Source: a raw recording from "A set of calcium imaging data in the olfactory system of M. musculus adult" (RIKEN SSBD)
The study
In vivo two-photon GCaMP imaging of the adult mouse olfactory system (sensory neuron cell bodies, their axon terminals in glomeruli, and mitral/tufted cells), comparing activity during nasal airflow and during odors at several dilutions.

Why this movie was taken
It is one trial of a series that includes airflow and odor (amyl acetate) trials; here the stimulus is an increase in nasal airflow, rates unknown. The tissue is olfactory bulb glomeruli, with signal inferred to come from mitral/tufted cell dendrites. GCaMP (variant and mouse line not recorded) brightens when calcium rises. Artificial sniffing is inferred, one cycle per 0.6 s. Stimulus times are not recorded; onset near 43 s is inferred from other signals in the series. Both panels show the same 441 x 24 µm strip. Top: fluorescence in gray, lightly smoothed. Bottom: dF/F against the mean of 36-41 s, blurred by 4 µm: black no change, red +30%, yellow +80%, white +150% or more, blue -25%, cyan -50%. The 275 frames are 0.102 s apart, each the mean of 3 scans, covering 36.0-63.9 s of a 70 s recording. There is no motion or bleaching correction, so drift or dimming can mimic change; detector offset is not subtracted.

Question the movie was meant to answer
Does calcium signal in this strip change when nasal airflow is increased, and if so where, when and in which direction?

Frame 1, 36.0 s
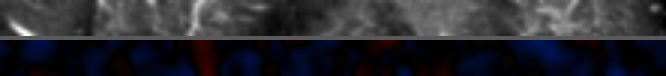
The olfactory bulb is at rest here, about 7 s before the inferred airflow increase. Its glomeruli are knots of neuropil where axons of sensory neurons sharing one odorant receptor release glutamate onto the dendritic tufts of mitral and tufted cells. Depolarised tufts admit calcium through NMDA receptors and voltage-gated channels, brightening GCaMP, while periglomerular and short-axon cells restrain both the axon terminals and the tufts. Resting GCaMP fluorescence reveals fine-textured neuropil and several brighter, branching processes, probably mitral/tufted dendrites, separated by dark gaps that may be glomerular borders or vessels.

Airflow can matter without added odor: in other work, rodent sensory neurons respond to mechanical stimuli as well as odorants [PMC12506969], and faster flow also changes delivery of background odorants. The trial therefore asks whether airflow excites these glomeruli, suppresses them through local inhibition, or does different things in different ones.

For now, calcium lies close to its pre-stimulus mean: small, scattered patches sit within about 8% of it, with no glomerulus-wide response. The most coherent rise, only about 7%, follows one bright dendrite-like process. It could be spontaneous or sniff-linked activity, but it is no larger than the scatter elsewhere, and slight tissue movement across such a bright edge could add to it; one frame cannot separate them.

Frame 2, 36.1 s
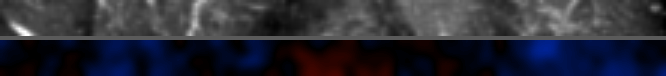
The glomeruli are still at rest, with no response spreading through a whole glomerulus. The roughly 7% rise along the bright dendrite-like process is gone after 0.1 s. Calcium clearance and unbinding from GCaMP usually take a few hundred milliseconds, so a real dendritic transient should have left a fading tail. The process shifts by at most about 0.2 µm between the two moments, enough to change its signal by only 1-2%, so noise is the likelier cause, perhaps with a little movement added, and spontaneous activity is less likely than it seemed.

A rise of about 3%, reaching 9% in patches, now covers the dim border and neighbouring neuropil near the middle of the strip, while the glomerulus holding the branching dendrites sits about 7% below its mean, most clearly beside its dark gap. Weak sniff-locked input could raise calcium in one glomerulus while another lies between sniffs, but noise or a focus change in dim tissue could do the same. Recurrence at the inferred 0.6 s sniff period would favour neural activity, though breathing-linked movement could share that rhythm.

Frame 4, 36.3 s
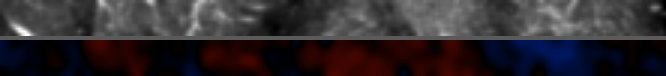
The glomeruli are still before the stimulus, but over 0.2 s a weak signal gain in the middle neuropil has lasted and spread. It first strengthened there to about 7%, then extended faintly into the neighbouring, more evenly bright glomerulus, which reaches about 5%. By 36.3 s, patches of the dendrite-rich neuropil on the other side of the dark border had gone from slightly below their mean to slightly above it. No patch rises more than about 12%, while the branching-dendrite glomerulus dips to about 9% below its mean and then partly recovers to 4% below.

Persistence over three frames makes random noise a poorer explanation for the middle patch. A resting sniff could weakly drive sensory axons and let calcium into some tufts, with different glomeruli lagging one another. However, short processes beside the dark border also become crisper, so a small focus shift may contribute. The dip among the branching dendrites is therefore not evidence of inhibition; repeats at the sniff period, without matching movement, would support neural activity.

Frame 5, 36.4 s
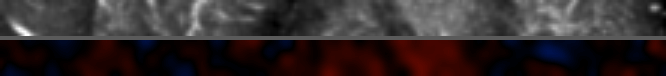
The evenly bright glomerulus now carries the strongest signal gain, about 8%, while the middle neuropil holds a weaker one of about 5% and the dendrite-rich patches beyond the dark border fade back toward their mean. The gain fills much of the glomerulus rather than following one process. That pattern would fit sensory axons sharing one receptor weakly driving many tufts together, with this glomerulus peaking later than its neighbours. Such an evenly textured area is also less sensitive to sideways movement than a lone bright dendrite, although a focus shift could still brighten it.

The branching-dendrite glomerulus has recovered to its mean, leaving only a small area below it. So quick a return argues against lasting inhibition. Sideways movement of about 0.2 µm or less is too small to dim a whole glomerulus, so a sniff-linked dip or a brief focus change fits better. Only about 0.4 s has passed, less than one inferred sniff cycle, so sniff-locking remains a guess. All of this precedes the inferred airflow increase and belongs to baseline variation.

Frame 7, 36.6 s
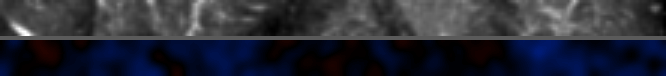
The weak gain in the glomeruli is ending, still well before the inferred airflow increase. The evenly bright glomerulus loses its elevated GCaMP signal in steps, remaining about 4% raised at 36.5 s and lying near its mean by 36.6 s. The branching dendrites turn down first, then the dendrite-rich neuropil beyond the dark border follows, so both now sit about 4-5% below their means.

If the gain was sniff-driven, the tufts are probably clearing calcium as sensory input lapses between sniffs, with each glomerulus on its own phase. A fall within 0.2 s is quick for GCaMP but possible for a small transient with a fast variant. A dip shared by so many glomeruli could equally be a focus shift, so it does not show inhibition. The branching dendrites' recovery noted at 36.4 s did not last, and one rise and fall cannot establish a sniff rhythm.

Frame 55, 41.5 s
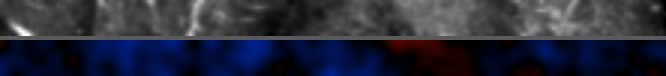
The glomeruli remain at rest about 1.5 s before the inferred airflow increase, and five seconds of baseline now show that their calcium follows a sniff-period rhythm. The dendrite-rich neuropil rises and falls by about 6% and the branching-dendrite glomerulus by about 5%, once every 0.60 s, matching the inferred sniff cycle. The evenly bright glomerulus cycles more weakly, by about 2%, and the middle neuropil mostly wanders slowly, with no clear cycle. The branching dendrites peak about 0.05 s after the dendrite-rich neuropil; the middle neuropil often rises first, but irregularly. Glomerulus-wide swings stay within about 12%, with no lasting rise or fall, so slow drift or dimming looks minor.

Sensory axons probably release glutamate at each artificial sniff, through mechanical sensitivity or background odorants, and each glomerulus receives that drive with its own strength and phase. Sideways tissue motion at this rhythm is under 0.1 µm, too small to produce the swings, and one rigid movement would not give neighbours different delays; rhythmic focus movement cannot be fully excluded. The momentary dip at 41.5 s is a trough of this cycle and does not show inhibition; an airflow response would have to exceed this cycling.

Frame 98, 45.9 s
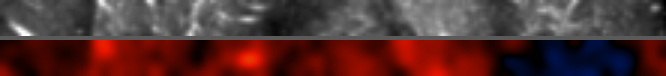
The airflow response begins in this interval: nearly the whole strip gains calcium signal together at about 43.4 s, close to the inferred increase. Within 0.3 s the dendrite-rich neuropil climbs to about 48% above baseline, with patches near 75%, the evenly bright glomerulus to about 43%, the branching-dendrite glomerulus to about 27% and the neuropil around the brightest process to about 22%. The middle neuropil barely responds at first and reaches 22% about half a second later. Stronger flow probably drives sensory axons broadly, through mechanical sensitivity or background odorants. The size far exceeds resting cycles, differs between neighbours and stops at dark borders, which favours neural excitation over a uniform optical change. A separate rise to about 17% in the evenly bright glomerulus at 42.3 s, before the inferred onset, shows that spontaneous or background events also occur.

The responses then part. By 45.9 s the evenly bright glomerulus still swings between about 17% and 36%, and the dendrite-rich neuropil between about 9% and 28%, so even their low points stay raised; the middle neuropil holds near 13-18%. The branching dendrites have returned to baseline by about 45.2 s, through adaptation, lost sensory drive or inhibition. The hot spot on the short processes is less secure, because they also look crisper and a focus shift may contribute.

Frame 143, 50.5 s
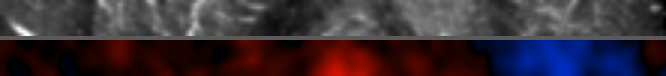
The glomeruli now diverge: the one holding the branching dendrites sinks below baseline, while excitation elsewhere wanes. Its average over each sniff cycle slides from about 3% below baseline just after 46 s to about 11% below near 50 s, and in the latest cycle it stays low throughout, from about 6% to 15% below. The loss fills the glomerulus and fades at its borders, while its dendrites keep their shape and its neighbours stay raised, so bleaching or a focus shift across the strip explains it poorly; local tissue tilt remains possible. Its tufts may be losing excitatory drive or being inhibited by periglomerular or short-axon cells. In odor experiments, suppressed tuft calcium was nearly always accompanied by reduced glutamate input [PMC8059884], so lost drive is at least as likely.

The evenly bright glomerulus kept cycling up to about 30-35% until 48.4 s, then fell within about a second and now lies only about 2-10% above baseline, perhaps through adaptation or growing inhibition. The dendrite-rich neuropil still peaks near 17% at each sniff, touching baseline between peaks, and the middle neuropil holds a broad gain of about 13%.

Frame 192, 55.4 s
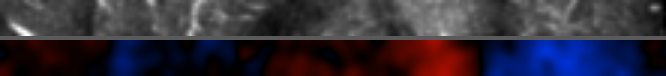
The glomeruli keep responding in opposite directions about 12 s after the inferred airflow increase. The glomerulus holding the branching dendrites stays below baseline through the latest cycle, from about 8% to 14% below, and its sniff-cycle average has been below baseline for nearly 10 s. The evenly bright glomerulus across the dark border stays above baseline, from about 7% at its low point to about 17%. Opposite, sustained changes in neighbours argue against bleaching or general dimming, though a local tilt remains possible. Local inhibition or lost sensory drive could hold one down while the other is still excited. The suppressed glomerulus still cycles with each sniff by about as much as at rest, so its tufts have probably not lost all sensory input.

The raised floor that the evenly bright glomerulus had lost at 50.5 s is partly back, with a rise to about 25% near 54 s, so that loss was not permanent, and steady adaptation alone explains it poorly. Slowly varying sensory drive or inhibition is a guess.

Elsewhere excitation has mostly faded: the middle neuropil has declined to near baseline, and the dendrite-rich neuropil cycles around baseline, as at rest.

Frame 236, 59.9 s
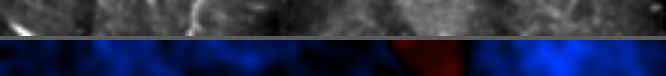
Several glomeruli lose signal together in this interval, between about 55.4 and 57 s. The dendrite-rich neuropil drops from near baseline to about 12% below, the evenly bright glomerulus from about 14% above to about baseline, and the branching-dendrite glomerulus from about 10% to 18% below, deepening to about 20%. At 59.9 s the branching glomerulus cycles between about 17% and 24% below baseline, its sniff-cycle average having been below baseline for some 14 s. The evenly bright one moves from slightly below baseline to about 4% above, the dendrite-rich neuropil stays about 6-15% below and the middle neuropil slightly below.

The simultaneous step, about 12 s after onset, probably marks the end of the flow increase, which would remove sensory drive from all of them at once. In an amyl acetate trial of the same strip, the dendrite-rich neuropil falls at the same time and also ends below baseline, which favours a stimulus-linked change over random focus drift; there, however, the branching glomerulus recovers instead of sinking. After-inhibition or adapted sensory input could leave tufts below rest, but neither is measured. A sideways shift of only about 0.1-0.2 µm accompanies the step, so a small focus change may add to it. The neuropil around the brightest process loses only a few percent, so uniform dimming cannot explain the deep, bordered loss.

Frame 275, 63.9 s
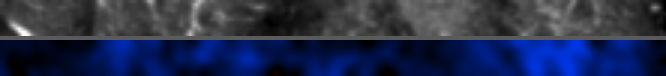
The glomeruli have lost their excitation 21 s after the inferred airflow increase, and the one holding the branching dendrites remains suppressed while still cycling. Its GCaMP signal climbs from about 20% below baseline at 63.2 s to about 6% below at 63.5 s, then returns to about 16% below. Similar brief climbs occur near 61.0 and 62.2 s, and its average over a sniff cycle eases unevenly from about 22% to 12-16% below. Suppression may therefore be starting to relax, but the sniff rhythm itself persisted throughout, so one high point is not new activity. Sensory axons probably still reach these tufts on each sniff, at a lower calcium level than at rest. The processes also look crisper at the high point; brighter dendrites would look so, but focus movement could contribute.

The evenly bright glomerulus reaches only about 2% above baseline at 63.4 s, slightly before its neighbour's high point, then falls to about 6% below. The dendrite-rich neuropil remains about 7-15% down and the middle neuropil about 8%, while neuropil beside the brightest process stays within about 4% of baseline, which argues against uniform dimming.

Overall, airflow probably excited nearly all these glomeruli at first, kept some excited for several seconds and left one suppressed for far longer; slow focus drift may account for part of the late, shallow losses.

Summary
Sensory-neuron axons excite mitral/tufted tufts within glomeruli, while periglomerular and short-axon cells can restrain both. GCaMP reports the resulting calcium, although the assignment to tufts is inferred. From 36 to about 43 s most glomeruli cycled weakly with a 0.60 s period, the inferred sniff rhythm: about 6% in the dendrite-rich neuropil, 5% in the branching-dendrite glomerulus and 2% in the evenly bright one, but no clear rhythm in the middle neuropil.

At about 43.4 s nearly the whole strip rose within 0.3 s: about 48% in the dendrite-rich neuropil, 43% in the evenly bright glomerulus, 27% in the branching-dendrite glomerulus and 22% around the brightest process. The middle neuropil followed about half a second later, reaching 22%.

The responses then parted. The branching-dendrite glomerulus was back at baseline by about 45.2 s and sank to about 10% below. The others declined over several seconds; the evenly bright glomerulus fell near 49 s and partly rebounded near 54 s. Between 55.4 and 57 s the dendrite-rich, evenly bright and branching-dendrite glomeruli lost signal together. The branching one reached about 20-25% below baseline near 58-60 s and eased unevenly.

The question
Yes. Calcium signal rises across nearly the whole strip at about 43.4 s, close to the inferred airflow increase, and the rise is several times larger than resting cycles. Its size and duration differ by glomerulus and respect borders; in the branching-dendrite glomerulus the direction reverses from brief gain to prolonged loss. In-plane movement stays within a few tenths of a micrometre, too little to explain glomerulus-wide changes. Stimulus times are unrecorded, however, and one trial cannot prove airflow caused the response. An amyl acetate trial of the same strip shows the same onset time, larger initial gains in most places and a similar reversal in the branching-dendrite glomerulus, so the pattern is not specific to airflow. Slow focus drift may contribute to the late losses.

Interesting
1. The branching-dendrite glomerulus gains signal for under 2 s, then loses it for the rest of the movie while still cycling with each sniff. Recruited inhibition or falling sensory drive could explain this; in odor experiments, tuft suppression nearly always came with less glutamate [PMC8059884]. I am confident of the sequence, not of its cause. Imaging glutamate or sensory axons here, with local GABA-receptor block, would help.

2. Several glomeruli step down together about 12 s after onset. The dendrite-rich neuropil does so at the same time in the odor trial, which suggests the stimulus ends then. The branching-dendrite glomerulus sinks further here but recovers after odor. An after-effect that depends on the stimulus or a small focus change could explain the difference. My confidence in the timing is high, in the cause low. Recorded flow, varied durations and a calcium-insensitive fluorophore would separate these.

3. Sniff coupling differs between glomeruli. The branching dendrites peak about 0.05 s after the dendrite-rich neuropil at rest and 0.06-0.08 s after it during the response, while the middle neuropil is excited with no clear rhythm. Respiration-coupled and tonic glutamate signals also coexist in other work [PMC8059884]. Lags are well supported here by many cycles but are shorter than one frame. Faster imaging aligned to recorded sniffs across flow rates could test whether flow shifts them.

